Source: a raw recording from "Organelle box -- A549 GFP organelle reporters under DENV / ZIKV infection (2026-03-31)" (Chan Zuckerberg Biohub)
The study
Live A549 human lung adenocarcinoma cells, each well carrying one GFP-tagged organelle marker, were imaged in 3D on a spinning-disk confocal every 6 h under Dengue virus infection, Zika virus infection or no infection (two replicate wells). The collection allows organelles and cell appearance to be compared across these conditions over time.

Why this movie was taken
It is one of 17 uninfected control fields with this marker, from well A3. Left panel: GFP-tagged EEA1, a marker for early endosomes, as a maximum projection that may not span the cells' whole depth, shown with gamma 0.7; the brightest parts can saturate. Right panel: label-free phase of the same field, one plane. There are only 4 frames, at 0, 6, 12 and 18 h after the first frame; in the infected wells, filming began a few hours after virus was added. Scale 0.352 µm per pixel. Cells can move, divide or detach unseen between frames. Contrast is fixed; bleaching, drift and focus are not corrected. No channel reports infection, and virtual-stain channels are not shown. Fields of one well may overlap and are not independent replicates.

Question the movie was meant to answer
Without added virus, how do the EEA1 signal and the cells' number, shape and arrangement compare across the four time points, if they change at all?

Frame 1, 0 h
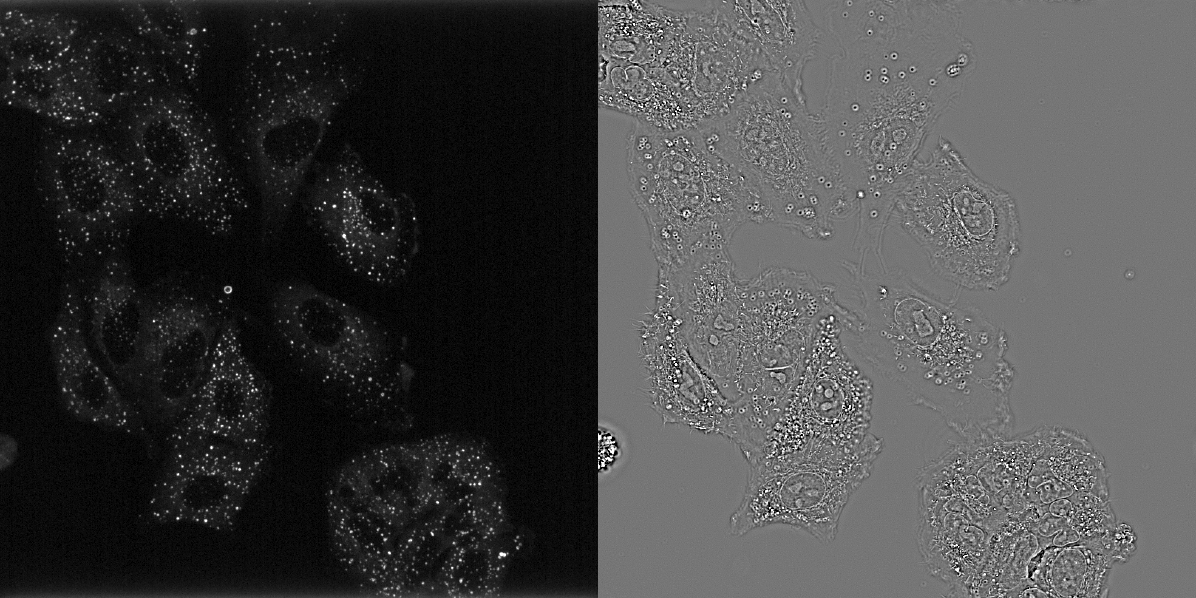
These A549 cells, a lung epithelial cancer line, are continuously taking up membrane and fluid. Incoming vesicles fuse into early endosomes, where cargo is sorted for recycling to the surface or for degradation. EEA1 helps by binding active Rab5 and the lipid PI3P on these membranes and tethering them for fusion, and it exchanges with a cytosolic pool. From other work, dengue and Zika viruses enter by endocytosis through this compartment, so this field without virus gives the baseline for endosomes and cells against which infected wells can be judged.

At the start, the early endosomes look typical: many small, separate EEA1 puncta spread through the cytoplasm over a dim, probably cytosolic haze, with the nuclei as dark ovals. The few dots over nuclei probably lie above or below them in the projection. Cells differ: some have crowded bright puncta, one gathers them beside its nucleus, and others show mostly haze, likely reflecting expression level or endosome load. A lone ring, about 2 µm across, lies in a gap between cells and could be a swollen vesicle or shed material.

Most cells are flat and attached, with a compact island, looser neighbours extending thin lamellae, and open space to grow into. One rounded cell at the field edge could be mitotic or dying.

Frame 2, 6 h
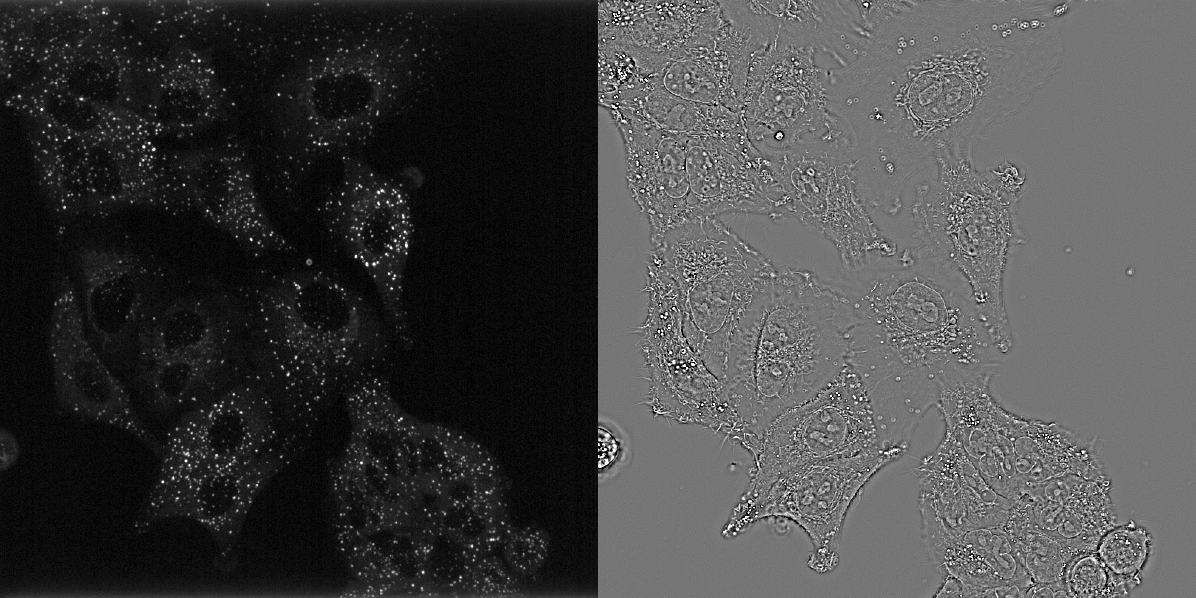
The early endosome network keeps its basic form while the cells around it move, reshape and cover more ground, from about 46% to 53% of the field. EEA1 remains in separate puncta over a dim haze, at about 60 to 70 per 1,000 µm² of cell in both frames, as expected if vesicle fusion and EEA1 exchange keep pace with sorting. In the cell at the right margin, which has probably drawn out into a spindle with a long tail, bright puncta that lay on one side of the nucleus now surround it. The cell has about as many puncta as before, roughly 100, but its brightest ones are about a third brighter. More fusion or cargo load could explain this, as could endosomes stacking in the projection; transport along microtubules as the cell repolarizes could explain the new positions.

The compact island has extended toward the central cells, narrowing the gap. Two neighbouring cells at its margin are now round, one clearly holding puncta; they may be dividing or newly divided, but no division was seen. The rounded cell at the opposite field edge is still round after 6 h, making ordinary mitosis less likely than a dying or loosely attached cell. The EEA1 ring, if the same object, has moved about 30 µm and dimmed, favouring loose material.

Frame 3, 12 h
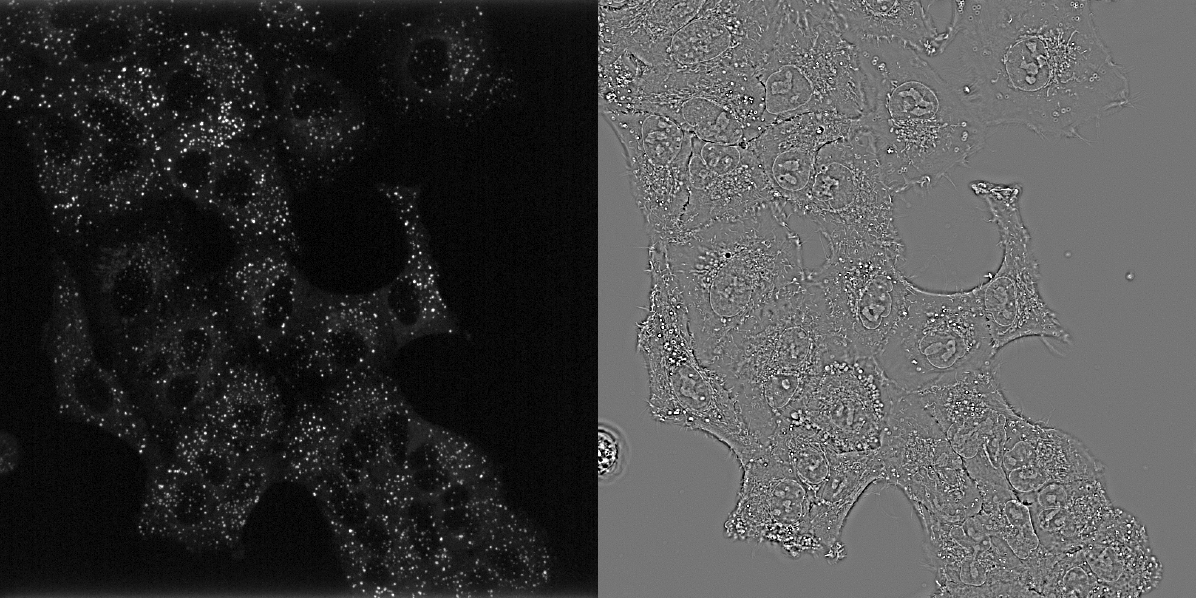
The separate groups have joined into one nearly continuous sheet, covering about 61% of the field, while their early endosomes remain dispersed EEA1 puncta. Growth of the sheet is not one-way: cells have also pulled out of a patch they occupied at 6 h, opening a new arc-edged gap roughly 35 µm across. Part of the spindle cell's body and its thin lamella lay there; now the patch is bare apart from a few fine strands, probably retraction fibres. The smooth concave rim suggests contractile actin pulling between adhesion points, as at concave epithelial edges elsewhere (PMC12527913), though actin is not labelled. More nuclei appear packed into the centre, from division, migration or both.

The lower island now meets the central cells. The round pair at its margin is gone and flat cells with puncta occupy its place, which favours completed mitosis and respreading over death, though detachment went unobserved if it occurred. The rounded cell at the opposite edge stays round, but its diffuse EEA1 signal has dropped by over a third since 6 h while other cells kept theirs. It may be leaking protein as it dies, though a shift in height could contribute.

The spindle cell, if it is the one now bordering the gap, has shifted and reshaped: its puncta run along an extended arm instead of ringing the nucleus. Its earlier perinuclear crowding was therefore probably tied to shape or polarity. Bright puncta now cluster beside nuclei in the upper group, so uninfected cells also vary in endosome clustering.

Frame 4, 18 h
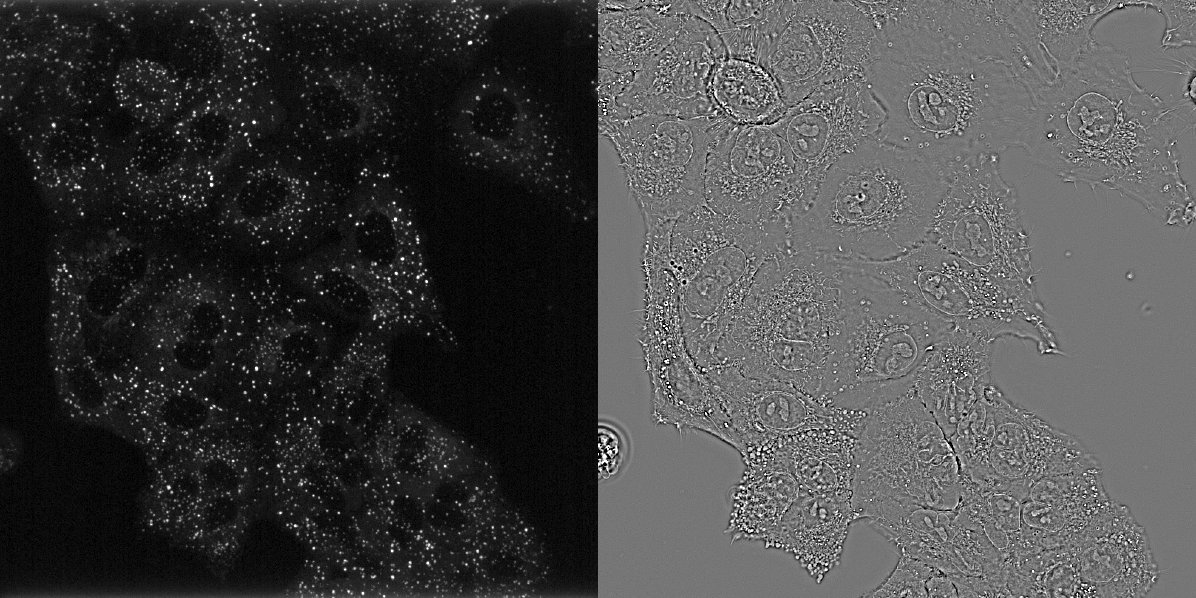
Cells have refilled the arc-edged gap, and the sheet now covers about 68% of the field while keeping its early endosomes as dispersed EEA1 puncta. Broad, flat cells occupy the former gap, and the cell once stretched along its far side has been incorporated or replaced. Spreading and migration probably did most of this, with division possibly adding cells. The outer margins and lower notch remain open.

The upper group's bright endosome cluster is no longer evident, and puncta there are more scattered. Endosome redistribution or cell movement could explain this; bleaching is unlikely, since typical puncta across the field are as bright as before. One upper cell has rounded up, with puncta throughout and no clear dark nucleus, consistent with mitosis, though chromosomes are unlabelled and overlying cytoplasm could hide a nucleus.

The rounded cell at the opposite edge is still round and granular, and its diffuse EEA1 signal is now less than half of its 0 h level, with a few puncta left. Loss of soluble protein from a dead or dying cell would fit. Across 18 h, this uninfected field shows reshaping and net filling of space, without a sustained field-wide change in EEA1 organization: puncta stay at about 60 to 70 per 1,000 µm² of cell.

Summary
A549 cells take up membrane and fluid into early endosomes, where EEA1 binds Rab5 and PI3P to tether vesicles for fusion before cargo is recycled or sent for degradation. At 0 h, the cells form loose groups and a compact island, with EEA1 in scattered puncta over a dim, probably cytosolic haze. By 6 h, the island has extended toward the central cells, two round cells sit at its margin, and one spindle-shaped cell carries bright puncta around its nucleus. By 12 h, the groups have joined into a nearly continuous sheet, but cells have also withdrawn from one patch and opened an arc-edged gap; flat cells replace the round pair, and puncta cluster beside nuclei in the upper group. By 18 h, broad cells fill that gap, the cluster is no longer evident, and one upper cell has rounded up, probably for mitosis. Spreading, migration and probably division built the sheet, while the endosomes stayed dispersed and punctate, as expected if fusion, sorting and EEA1 exchange remain balanced.

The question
The movie answers this largely for this field. Without added virus, EEA1 remains in separate puncta in all four frames, at a nearly steady 61 to 69 per 1,000 µm² of cell and with steady typical brightness; cell-to-cell differences persist and clustering is local and temporary. The cells change more: they cover about 46, 53, 61 and 68% of the field, visible nuclei rise from roughly 25 to the mid-thirties by eye, separate groups merge by 12 h, and an arc-edged gap opens between 6 and 12 h and closes by 18 h. Cell shapes vary between flat, spindle and round. Three other uninfected fields, one from the same well and two from the other, also gained cover (61 to 91%, 39 to 62% and 46 to 70%) with 61 to 76 puncta per 1,000 µm², so the pattern is not peculiar to this field. Division, entry into the field and spreading cannot be separated at 6 h intervals. Counts depend on the detection threshold, and focus, projection depth and saturation limit finer comparisons. Infected cells were not compared, so this shows what uninfected cells can do but not the effect of virus.

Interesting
1. The rounded cell at the field edge loses more than half of its diffuse EEA1 signal over 18 h while keeping some puncta, and the other cells do not dim. Leakage of soluble EEA1 from a dying cell, with membrane-bound EEA1 left behind, is a possible reading. Confidence is moderate, because the cell is cut by the field edge and may change height. A membrane-impermeant dye would test it.

2. Puncta surround the nucleus in the spindle cell at 6 h and line an extended arm at 12 h, if it is the same cell. Endosome position may follow cell polarity and microtubules. Confidence is moderate because of tracking and projection. Minute-scale 3D imaging with labelled tubulin, with and without dynein inhibition, would help.

3. The rounded upper cell at 18 h keeps many separate puncta, suggesting that early endosomes persist as discrete compartments through rounding. In other human cells, EEA1 endosomes in metaphase lie mostly in the cytoplasm away from the spindle (PMC6163544). Mitosis is probable but unproven. A DNA label and imaging every few minutes could confirm it and show how endosomes are shared between daughters.

4. Ring-like vesicles without matching EEA1 rings stand out in phase in several upper cells at 0 h and less so later. They could be vacuoles, macropinosomes past the EEA1 stage or lipid droplets. A real decrease is uncertain: focus differs between 0 h and the later frames, and some vesicles are still there at 6 h with altered contrast. Lipid dyes, LAMP1 and phase at several depths would test this.

